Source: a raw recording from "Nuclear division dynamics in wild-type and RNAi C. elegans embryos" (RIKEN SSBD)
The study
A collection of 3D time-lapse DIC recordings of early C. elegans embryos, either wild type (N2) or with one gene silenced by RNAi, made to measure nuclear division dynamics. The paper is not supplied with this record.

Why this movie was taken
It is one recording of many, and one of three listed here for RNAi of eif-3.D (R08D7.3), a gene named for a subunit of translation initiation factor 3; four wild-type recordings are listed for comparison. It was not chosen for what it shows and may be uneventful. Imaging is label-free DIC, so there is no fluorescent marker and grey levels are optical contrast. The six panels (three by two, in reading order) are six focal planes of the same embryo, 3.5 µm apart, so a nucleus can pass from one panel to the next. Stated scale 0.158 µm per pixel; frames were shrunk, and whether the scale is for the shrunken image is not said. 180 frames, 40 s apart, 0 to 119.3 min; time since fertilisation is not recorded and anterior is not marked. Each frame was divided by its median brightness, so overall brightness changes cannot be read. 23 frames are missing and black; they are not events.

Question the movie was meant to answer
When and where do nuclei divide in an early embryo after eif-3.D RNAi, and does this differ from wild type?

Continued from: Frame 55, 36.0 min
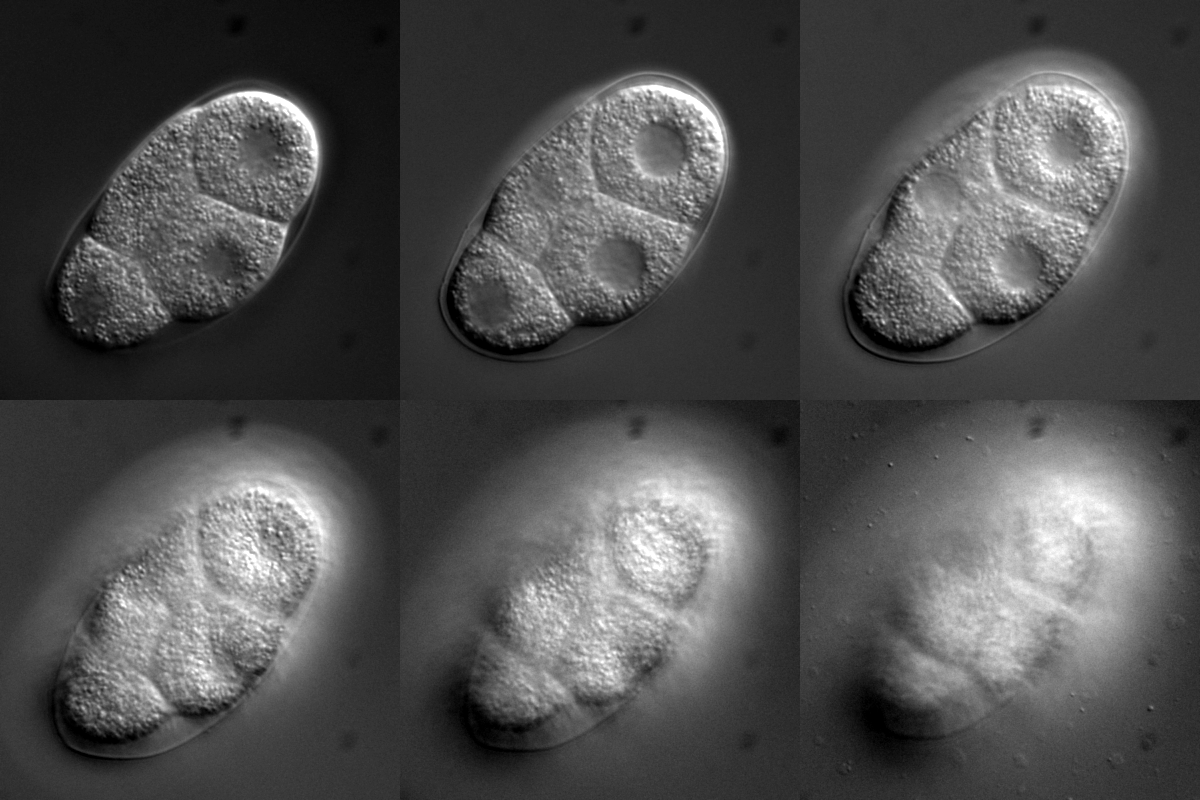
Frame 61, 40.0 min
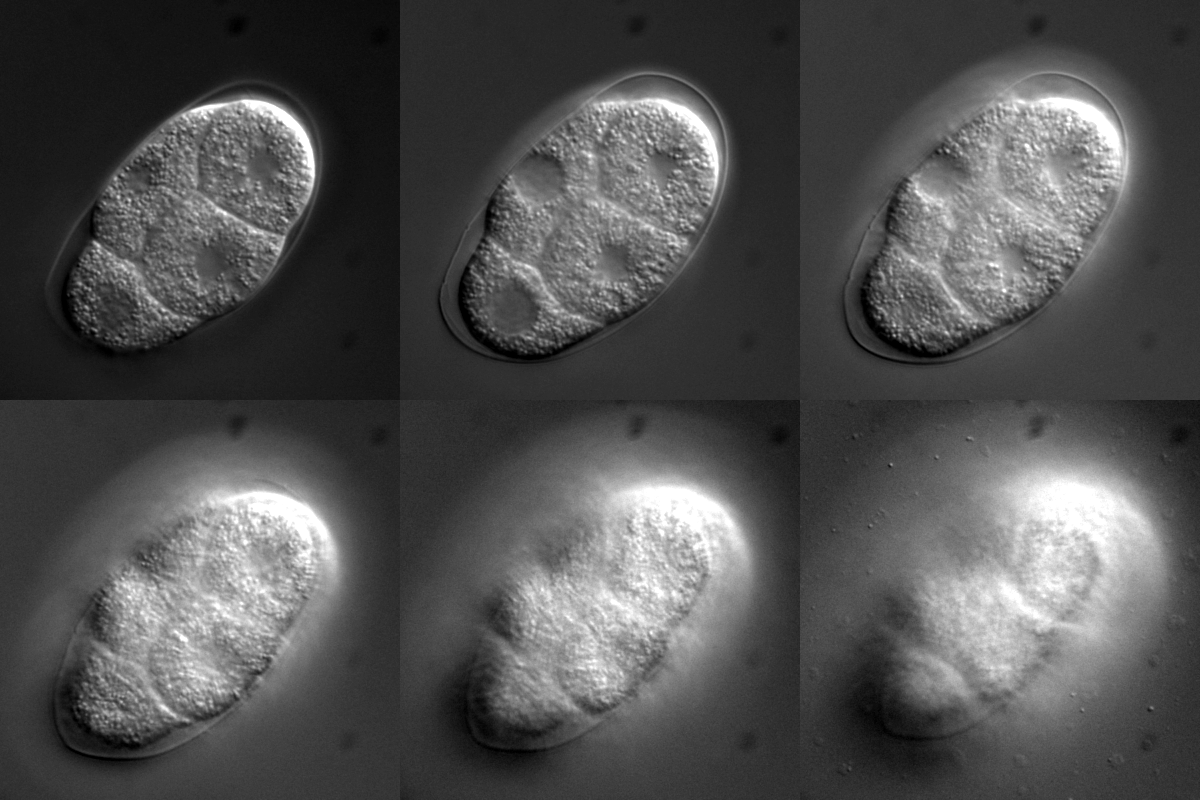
ABa and ABp are entering mitosis together, while EMS and P2 remain in interphase or early prophase. The two AB nuclei were still large, sharp discs at 36.7 min. They lost definition from about 38 min, and by 40 min each has contracted to a small, blurred clear area invaded by granular cytoplasm. This fits nuclear envelope breakdown at about 39 to 40 min, when spindle microtubules would normally capture the chromosomes, though neither is visible here.

EMS's nucleus has instead enlarged and become distinct in a higher plane, shifting slightly anteriorly; P2's stays round and intact. The AB daughters therefore lead, as in wild type. Their breakdown comes about 14 to 17 minutes after AB's own, with no gross delay evident, but the controls must judge that.

The embryo has drawn back from the anterior shell and a notch has formed between ABa and EMS, perhaps as ABa's cortex stiffens for mitosis. The ABp-P2 cleft has meanwhile flattened further, so not all cells are rounding up.

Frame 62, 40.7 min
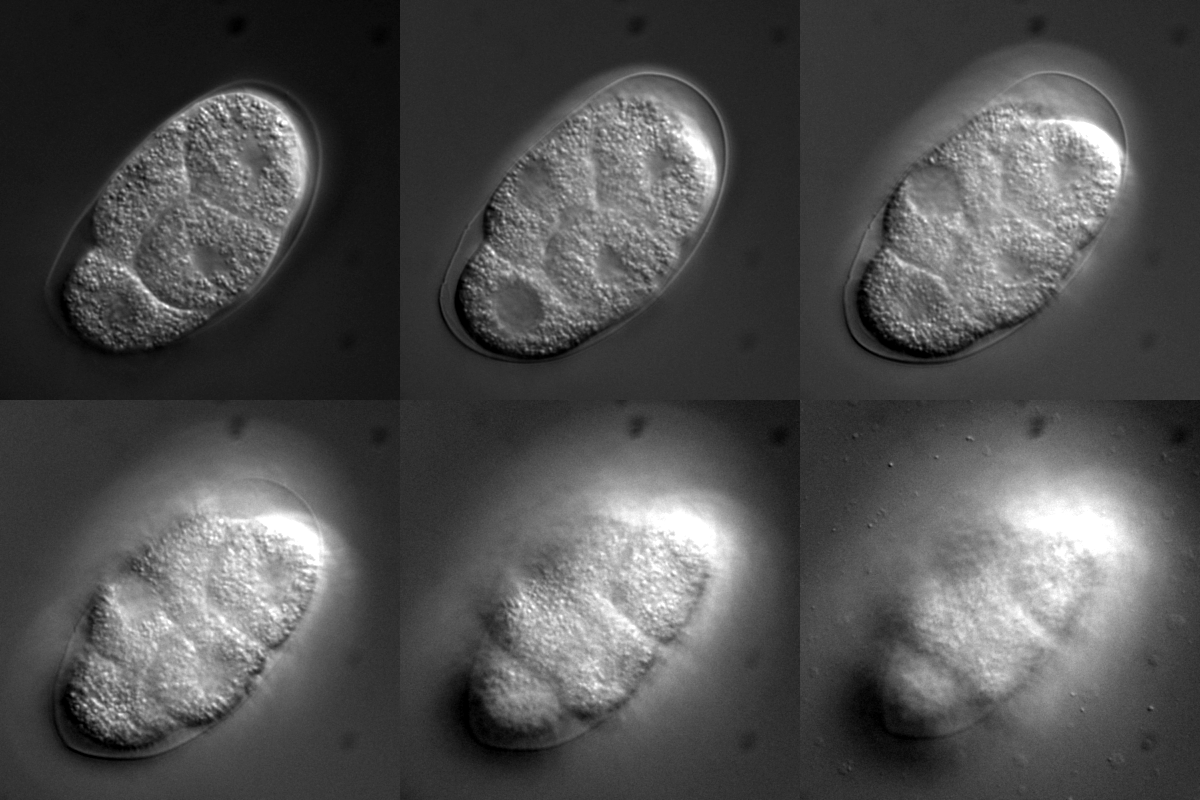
ABa and ABp are still in mitosis, with no furrow yet, while EMS and P2 keep intact interphase or early-prophase nuclei. The main change is a tilt or roll in depth. The EMS and P2 nuclei now lie up to one plane deeper, and ABa reaches further anteriorly in the upper planes but has withdrawn in the deeper ones. The shell's outline stays similar, so the cells probably moved within it, though a focus shift may contribute.

The four cells lie side by side in this view, so it looks roughly along the left-right axis, where wild-type ABa and ABp spindles align before skewing to set body handedness. Elongation of those spindles could be pushing the cells, but it would be early and cannot be distinguished from passive rolling. In upper planes the anterior notch has smoothed; deeper down, a dorsal notch now separates ABa from ABp. These shifts weaken my earlier suggestion that ABa stiffening made the anterior notch.

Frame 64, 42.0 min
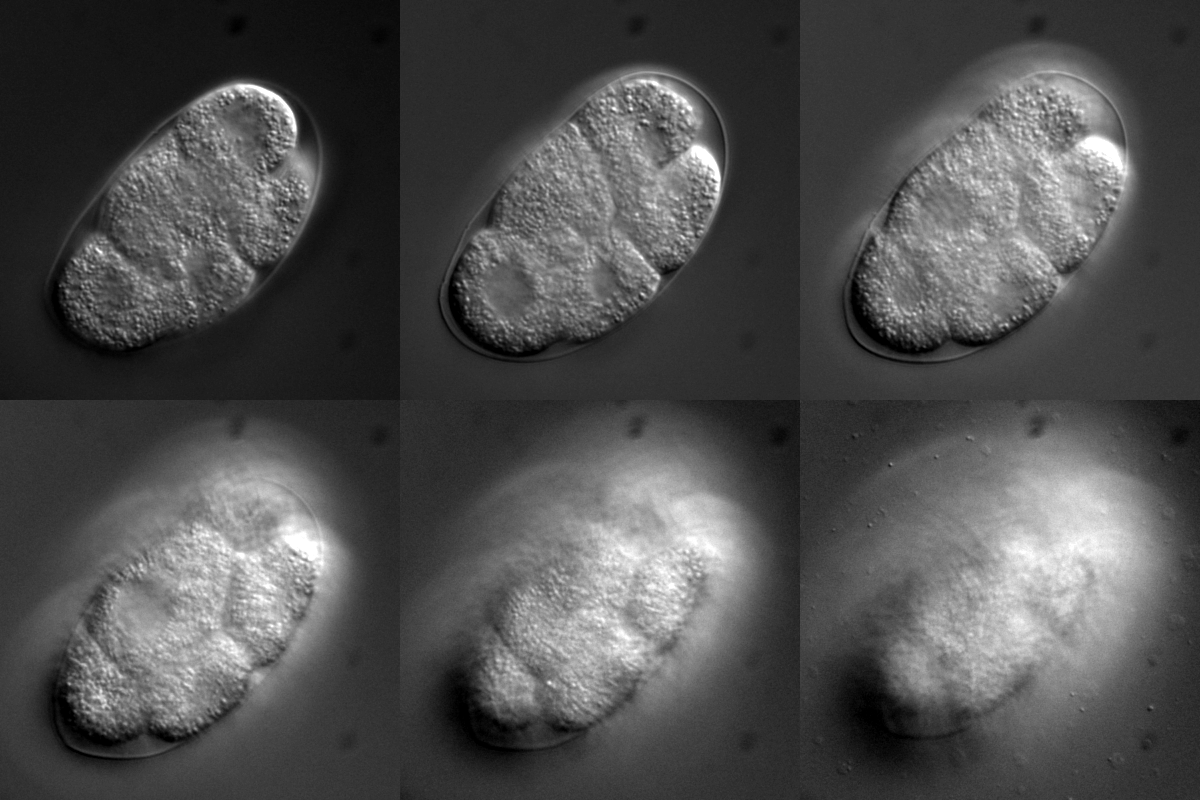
ABa is now in cytokinesis: a new, deep cleft cuts its formerly smooth anterior surface, separating a lobe in the upper planes from one lying more dorsally and deeper. The older ABa-ABp dorsal notch persists, so this is a new furrow. It appears about 2 to 3 minutes after nuclear breakdown, but its inner end is unclear, so separation may be incomplete.

The daughters are offset in depth and along the anterior axis, as expected of a skewed, roughly left-right spindle. This favours spindle elongation as one cause of the earlier shift over passive rolling alone. If the upper planes face the viewer and the image is not mirrored, the left daughter leads anteriorly, as in wild type.

ABp has changed shape and the cleft beside P2 now reaches higher planes, but its own furrow cannot be identified. EMS's nuclear area is deeper and hazier, possibly from early mitosis or tilt; P2's remains visible. The AB lineage still leads.

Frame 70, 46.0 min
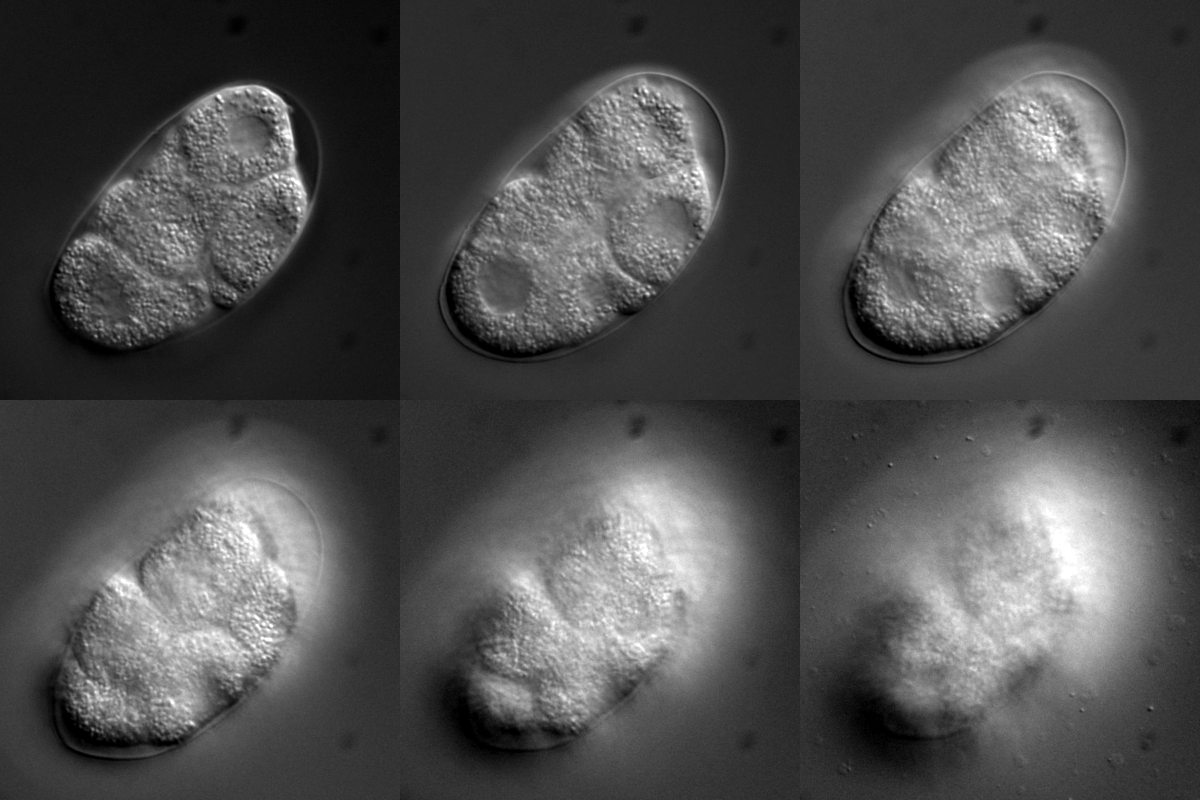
EMS has entered cytokinesis while the AB granddaughters are already back in interphase. EMS's hazy clear area faded after about 43.3 min, so mitosis, rather than tilt alone, now explains the earlier haze. Its ventral surface was nearly smooth at 44.7 min; by 46 min a deep furrow separates an anterior lobe, prospective MS, from a posterior one, prospective E. In wild type, P2's Wnt and Src signalling orients this spindle along the anterior-posterior axis and makes E endodermal; the division axis fits, but fate cannot be read here.

ABa's two daughters have rebuilt round nuclei and flattened against each other, nearly closing their anterior cleft as mitotic tension probably eased. A nucleus also appears in ABp's territory, probably in one daughter, though its sister is not identifiable.

P2's nucleus remains intact, so the wild-type order, AB cells then EMS then P2, is holding. EMS furrows roughly 3 to 4 minutes after ABa, with no gross eif-3.D delay evident.

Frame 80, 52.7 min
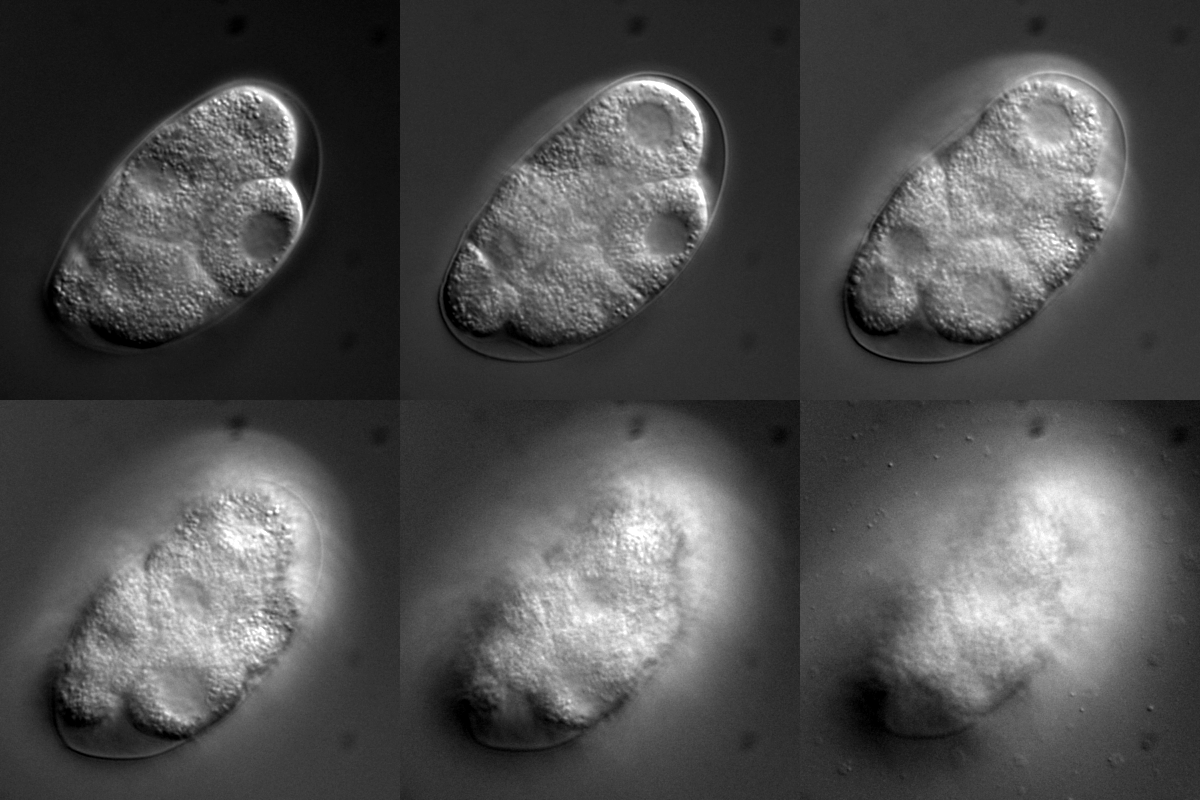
P2 has divided, completing the order AB cells, EMS, then P2 expected in wild type. Its nucleus lost definition around 47 to 48 min, the cell lengthened with a granule-poor centre by 49.3 min, and a small cell was already being cut off at its posterior-ventral end by 50 min. This is probably P3, the germline precursor, leaving the larger, more dorsal C near the upper surface. P3 lies against E; in wild type, MES-1/SRC-1 signalling between P2 and its EMS/E neighbour reverses P2's polarity so that P3 forms on that side.

P3 and E now have round nuclei side by side. The large nucleus deep on the dorsal posterior side was already there at 49.3 min, before P2 had divided, so it belongs to an ABp daughter; C's own nucleus is not yet distinct.

The two clearest AB granddaughter nuclei have enlarged and remain intact, so those cells are still in interphase or early prophase, about 10 minutes after ABa's furrow. P2 divided roughly 4 minutes after EMS, so no gross eif-3.D delay is evident.

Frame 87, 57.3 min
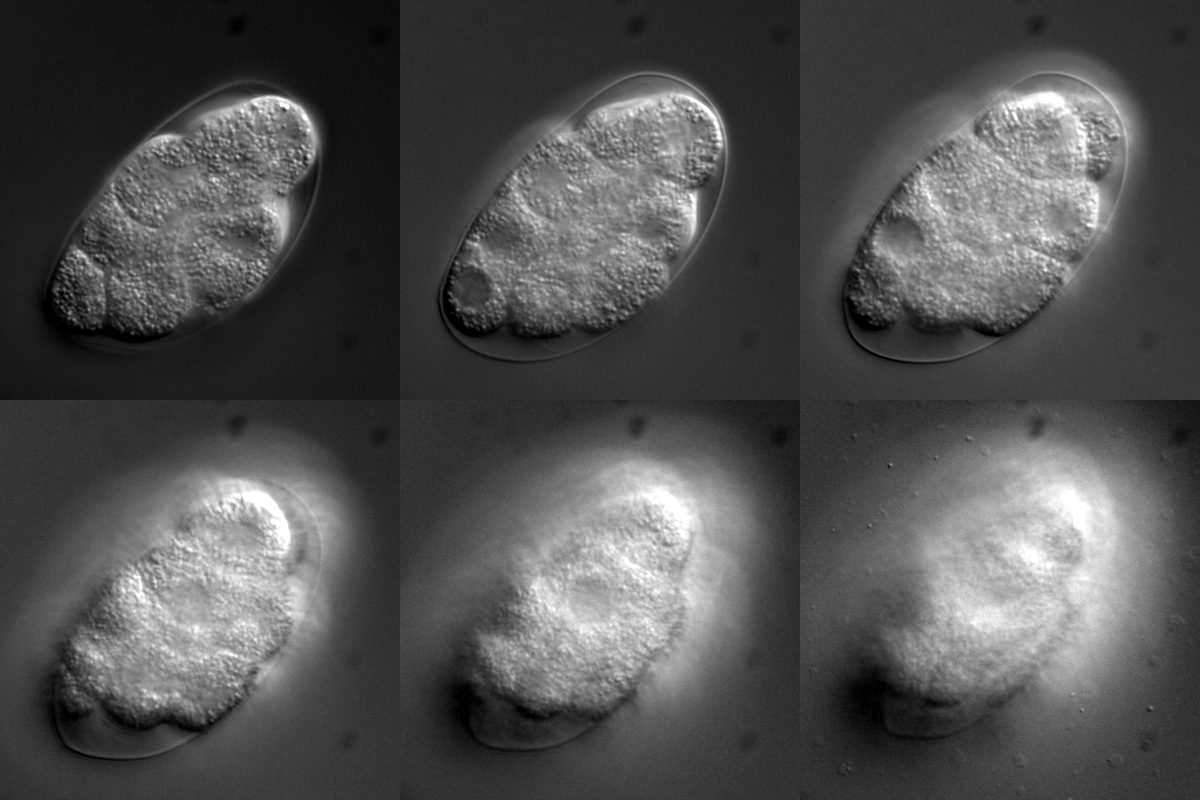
The AB granddaughters have entered mitosis nearly together and begun cytokinesis, starting the next AB round ahead of the EMS and P2 descendants. Their large nuclei were fading by 54.7 min and mostly gone by 56 min, consistent with envelope breakdown. The most anterior cell lengthened along the shell; by 56.7 min a boundary marked off part of it, and by 57.3 min rounded lobes were offset in depth. Its dorsal neighbour is reshaping, but its furrow is unclear. About 14 to 16 minutes separate this round from ABa's furrow, so no gross eif-3.D slowing is evident without controls.

The large dorsal posterior cell lost its nucleus in step with these cells, broadened and gained a surface notch, so it is an ABp daughter dividing with the rest rather than a P2 descendant.

E, on the ventral side, and P3, at the posterior pole, keep intact nuclei lying next to each other, and a deep central nucleus, probably MS's, sharpens. All three lag the AB round, as in wild type. C's nucleus is too hazy near the upper surface to stage.

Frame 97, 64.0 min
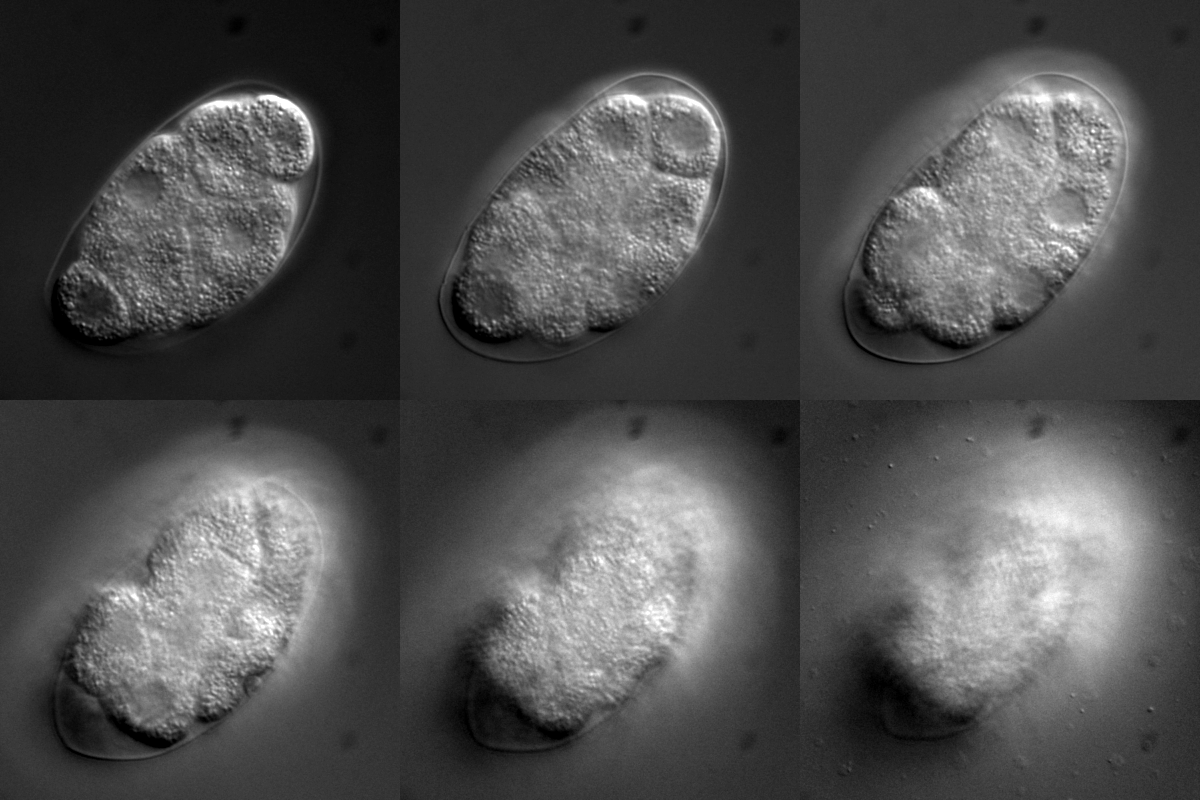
The eight AB-lineage cells have probably now formed and returned to interphase, and the next mitoses are starting in the two EMS daughters, MS and E. The anterior lobes that were cleaving at 57.3 min separated by about 59 min. By 62.6 to 64 min, their daughters hold round nuclei on either side of a clear boundary and have spread against one another and the shell, as expected when mitotic cortical tension falls.

MS's large deep central nucleus was distinct through 60 min. By 62.6 min it had become an elongated clear area, and by 64 min no nuclear outline remains, which suggests envelope breakdown. E, just behind it on the ventral side, has rounded up: its nucleus was a sharp disc at 60 min, is blurred by 62.6 min and is only a hazy clear zone at 64 min. A notch is opening on the ventral surface between the two rounded cells. In wild type, MS and then E divide soon after this AB round.

A nucleus deep in the dorsal posterior appeared at about 59 min, just after the ABp daughter there divided, and stays intact; it is probably an AB cell's. P3's nucleus at the pole also remains intact, so the germline still lags without an obvious eif-3.D defect.

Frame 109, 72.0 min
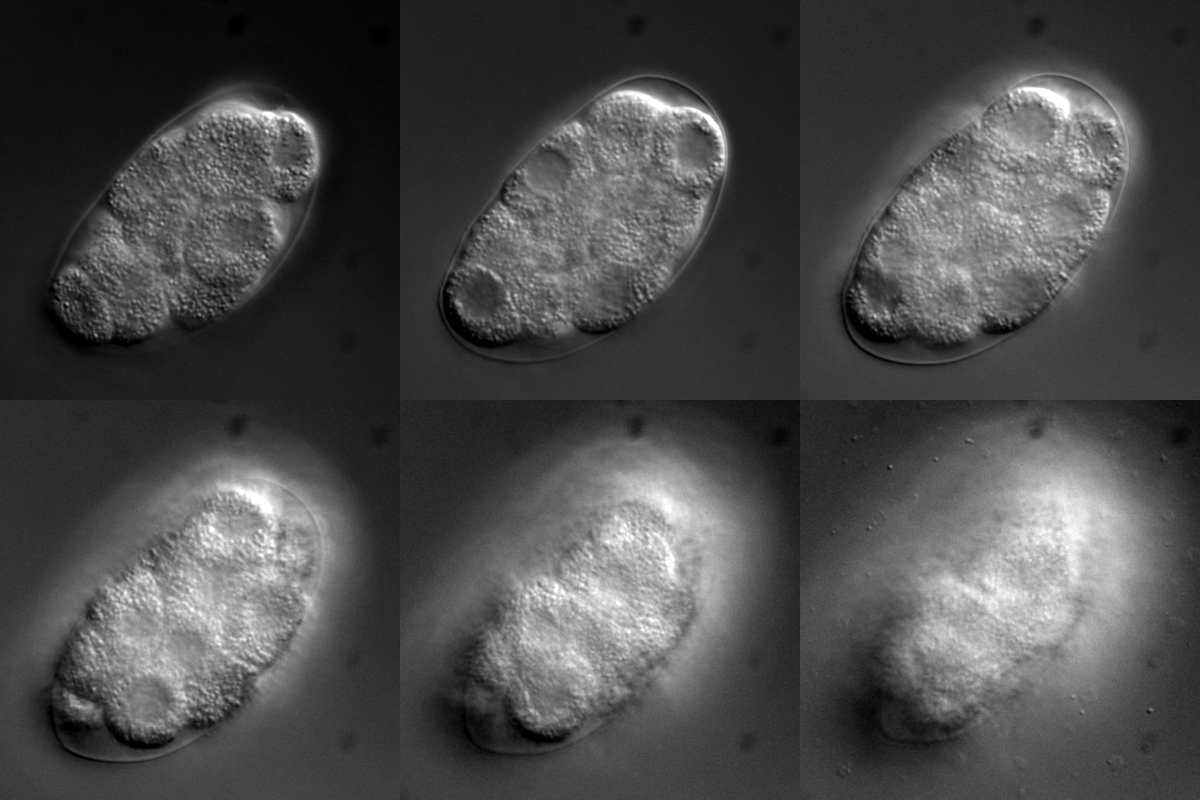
MS and E have both divided and returned to interphase, and C has probably followed. MS stretched out deep in the embryo at 64.6 min, and by 65.3 min a rounded anterior daughter (MSa) was set apart from a more dorsal posterior one (MSp). E lengthened along the long axis over the same minute and was cut into Ea and Ep by 66 min, so the two EMS daughters divided within about a minute of each other. The notch on the ventral surface between the MS and E cells was deepest at 65.3 min, when both were rounded, and shallowed by 68 to 69.3 min as the cells pressed together, fitting cortical tension rising for division and then easing.

Ea and Ep showed nuclei from about 68 min, and nuclei of both MS daughters were visible by 69.3 min. C's superficial nucleus was visible at 66.7 min, faded by about 69 min, and by 72 min a new boundary crosses its territory.

The anterior AB nuclei remain large and intact, some of these cells have rounded away from the shell, and P3 at the pole still has its nucleus. The order MS and E, then C, with P3 lagging, is the wild-type one, so no gross eif-3.D timing defect shows.

